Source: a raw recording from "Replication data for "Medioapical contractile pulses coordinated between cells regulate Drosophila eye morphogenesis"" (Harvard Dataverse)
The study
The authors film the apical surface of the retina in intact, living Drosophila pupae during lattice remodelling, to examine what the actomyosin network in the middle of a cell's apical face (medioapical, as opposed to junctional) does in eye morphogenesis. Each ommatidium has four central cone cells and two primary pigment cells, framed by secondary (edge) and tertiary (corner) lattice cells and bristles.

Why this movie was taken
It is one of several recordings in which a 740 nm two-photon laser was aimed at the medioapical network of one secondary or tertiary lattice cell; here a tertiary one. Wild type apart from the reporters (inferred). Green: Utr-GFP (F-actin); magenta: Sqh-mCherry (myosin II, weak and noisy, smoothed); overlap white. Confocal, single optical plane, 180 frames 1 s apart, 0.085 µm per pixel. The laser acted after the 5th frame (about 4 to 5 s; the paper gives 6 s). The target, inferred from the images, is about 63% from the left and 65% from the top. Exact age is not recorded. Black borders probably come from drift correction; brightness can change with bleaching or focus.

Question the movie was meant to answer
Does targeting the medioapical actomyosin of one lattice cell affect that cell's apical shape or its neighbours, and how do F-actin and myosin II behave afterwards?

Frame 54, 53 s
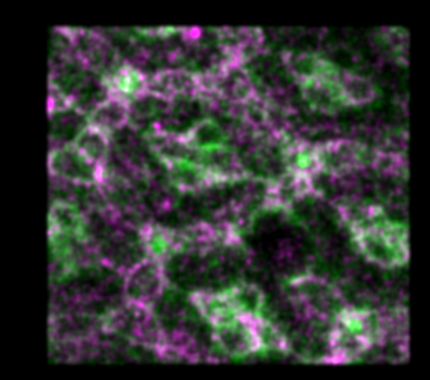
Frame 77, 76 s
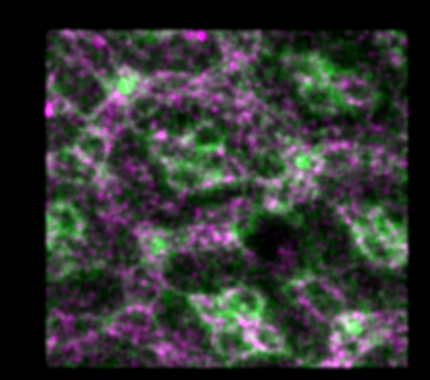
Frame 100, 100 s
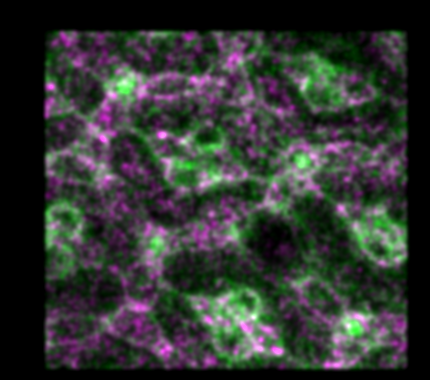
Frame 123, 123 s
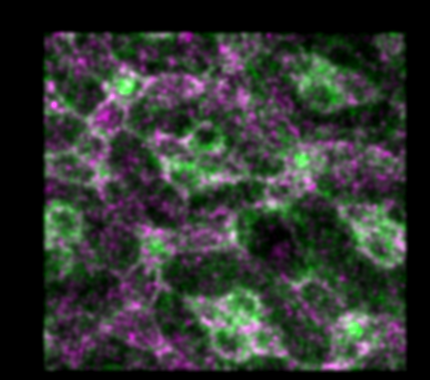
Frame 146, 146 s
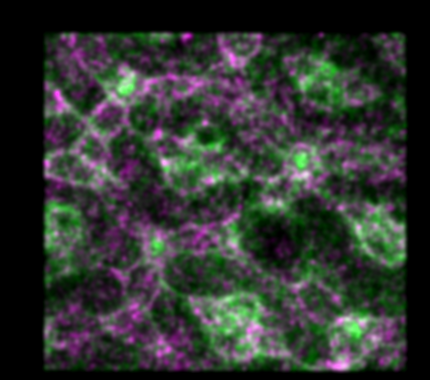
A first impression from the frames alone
Target and adjacent primary pigment cell lose their visible border and end inside one common actomyosin outline. Frames: before the laser the target has a traceable rim on this side. Afterwards the rim fades, and by about 139 to 180 s a nearly continuous Utr-GFP/Sqh-mCherry outline runs around the target and pigment cell together, with only diffuse F-actin where the border should be. The target's contacts with its three lattice neighbours stay sharp, and its border with the other primary pigment cell becomes sharper. Knowledge: laser wounds in other Drosophila pupal epithelia can break down borders and fuse cells. Inference: this one junction may be thinned, lost or locally fused. A border out of plane or masked by low reporter is equally possible, as there is no membrane marker.

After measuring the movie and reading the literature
Laser-hit eye cell loses border with one neighbour
In one film of a fly pupal eye, after a laser hit the middle of one small cell, the actin-and-myosin line between it and one of its three larger neighbours faded within about 30 seconds, and the myosin line did not return in three minutes; whether the cells actually joined was not tested.

Whether the two cells joined cannot be tested here: there is no membrane or junction marker, no mixing assay and one optical plane. What is seen is loss of a visible actomyosin border, in 1 of the target's 3 pigment-cell borders, in one movie.

Before the laser, a clear myosin arc separates the targeted tertiary cell from the primary pigment cell on its right. The dark wound zone starts inside the target and grows to this border as it fades; by about 30-45 s the arc is gone. Its myosin strength drops to 24% by frames 51-70 and 17% at the end, while five remote borders never fall below 52%. Late averages show one continuous myosin outline around target and pigment cell. Longer late averaging windows and hand-placed endpoints add uncertainty, but the remote borders were measured with the same windows.

The three pigment-cell borders differ: the right one is lost, the central one keeps its myosin but drops to about 60% in F-actin, and the bottom one fades to 31% in myosin and returns to 87%. F-actin is not fully merged: it returns to 41% at the lost border, with fibres and a lasting intensity step.

The two pigment cells with fading borders also dim to about half in myosin over tens of seconds; only the one whose border returns recovers it. This suggests a disturbance of the whole neighbour: leak, shared cytoplasm or signalled relaxation. Target and pigment cell dim together instead of converging, which speaks against simple mixing. The right cell's F-actin recovers at its far end.

Repeat is partial. In the only other tertiary ablation the right F-actin border falls to about 40% and the right pigment cell dims, but in myosin the bottom border falls as much, so selectivity and the link to dimming do not repeat. Of four secondary ablations, two keep a nearly closed F-actin rim by eye, one is ambiguous and one unreadable; the sector test failed its positive control. Specificity to tertiary cells is not shown.

The best account is collateral wounding of the nearest border (about 55%); fusion is possible (about 22%). The nearest opened paper, PMC13597085, proves fusion with border breakdown around laser wounds in pupal notum, from about 10 minutes. What is left as new is one fast, one-sided event in the retina. The source paper could not be opened. If real, an ablation aimed at a cell's middle can also damage a neighbour's border, which matters when neighbour responses are read as mechanical.

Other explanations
(a) Membrane breach with true fusion of target and right PPC (about 22%). For: myosin border gone for at least 130 s; one myosin outline; target and PPC myosin close at the end (18 vs 21); the PPC dims at both ends; fusion around laser wounds is proven in pupal notum. Against: target and PPC fall together rather than converge; one small bleached cell hardly explains a 50% loss in a larger one; the F-actin step persists (though bound Utr-GFP could keep it); in the notum, border loss lags mixing by over 10 min.
(b) Border tilted or moved out of plane (about 13%). For: one plane; wound shape changes. Against: the same PPC's borders with cone cells and lower lattice cell stay visible in the same frames.
(c) Reporter bleaching or depletion at an intact border (about 7%). For: bleached target, slow myosin return possible. Against: gradual fading after the pulse; the bottom border recovers.
(d) Noise, blur or ordinary pulsing (about 3%). For: a broad null; remote borders vary down to 52%. Against: 17% left, in all late windows.
PPC dimming (leak, shared cytoplasm, calcium or relaxation response) is not resolved; the first few seconds could include scatter bleaching.

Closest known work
PMC13597085 (passages read), nearest: laser wounds in Drosophila pupal notum cause apical 'border breakdown' (loss of p120ctn and E-cadherin) shown to be cell fusion by GFP mixing (n = 11 cases). Same: pupal epithelium, laser, border lost, one outline. Differs: notum, large wound, fusion among surviving cells, border loss from about 10 min, with junction markers and a mixing test. Left as new here: one event in the retina, a single-cell hit, one neighbour, about 30 s, in actomyosin only.
PMC479041 and PMC7860123 (abstracts only): syncytia around larval and adult epidermal wounds.
PMC12848579 (passages read): actin fibres in primary pigment cells connect to junctions and emerge from about 30-33 h APF; a possible identity of the late fibres; not an ablation match in the passages read.
PMC6424563 (abstract only): medial-apical laser ablation in Xenopus used for mechanics.

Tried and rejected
Perpendicular ridge detector: jumped to neighbouring structures, with a null as large as real borders; it also reported dips at some lattice contacts of the target (e.g. left secondary 34 to -9 to 34 in myosin) that cannot be trusted. Radial sector rim test: failed its positive control, so not used as evidence. Mixing test from reporter levels: inconclusive, leaning against simple mixing. Drift of up to about 5 px corrected; field levels 0.93 (F-actin) and 0.85 (myosin). Not run: length-matched windows, minimal-path test in the secondary movies. A check opened an unrelated paper by a wrong id and was not used.

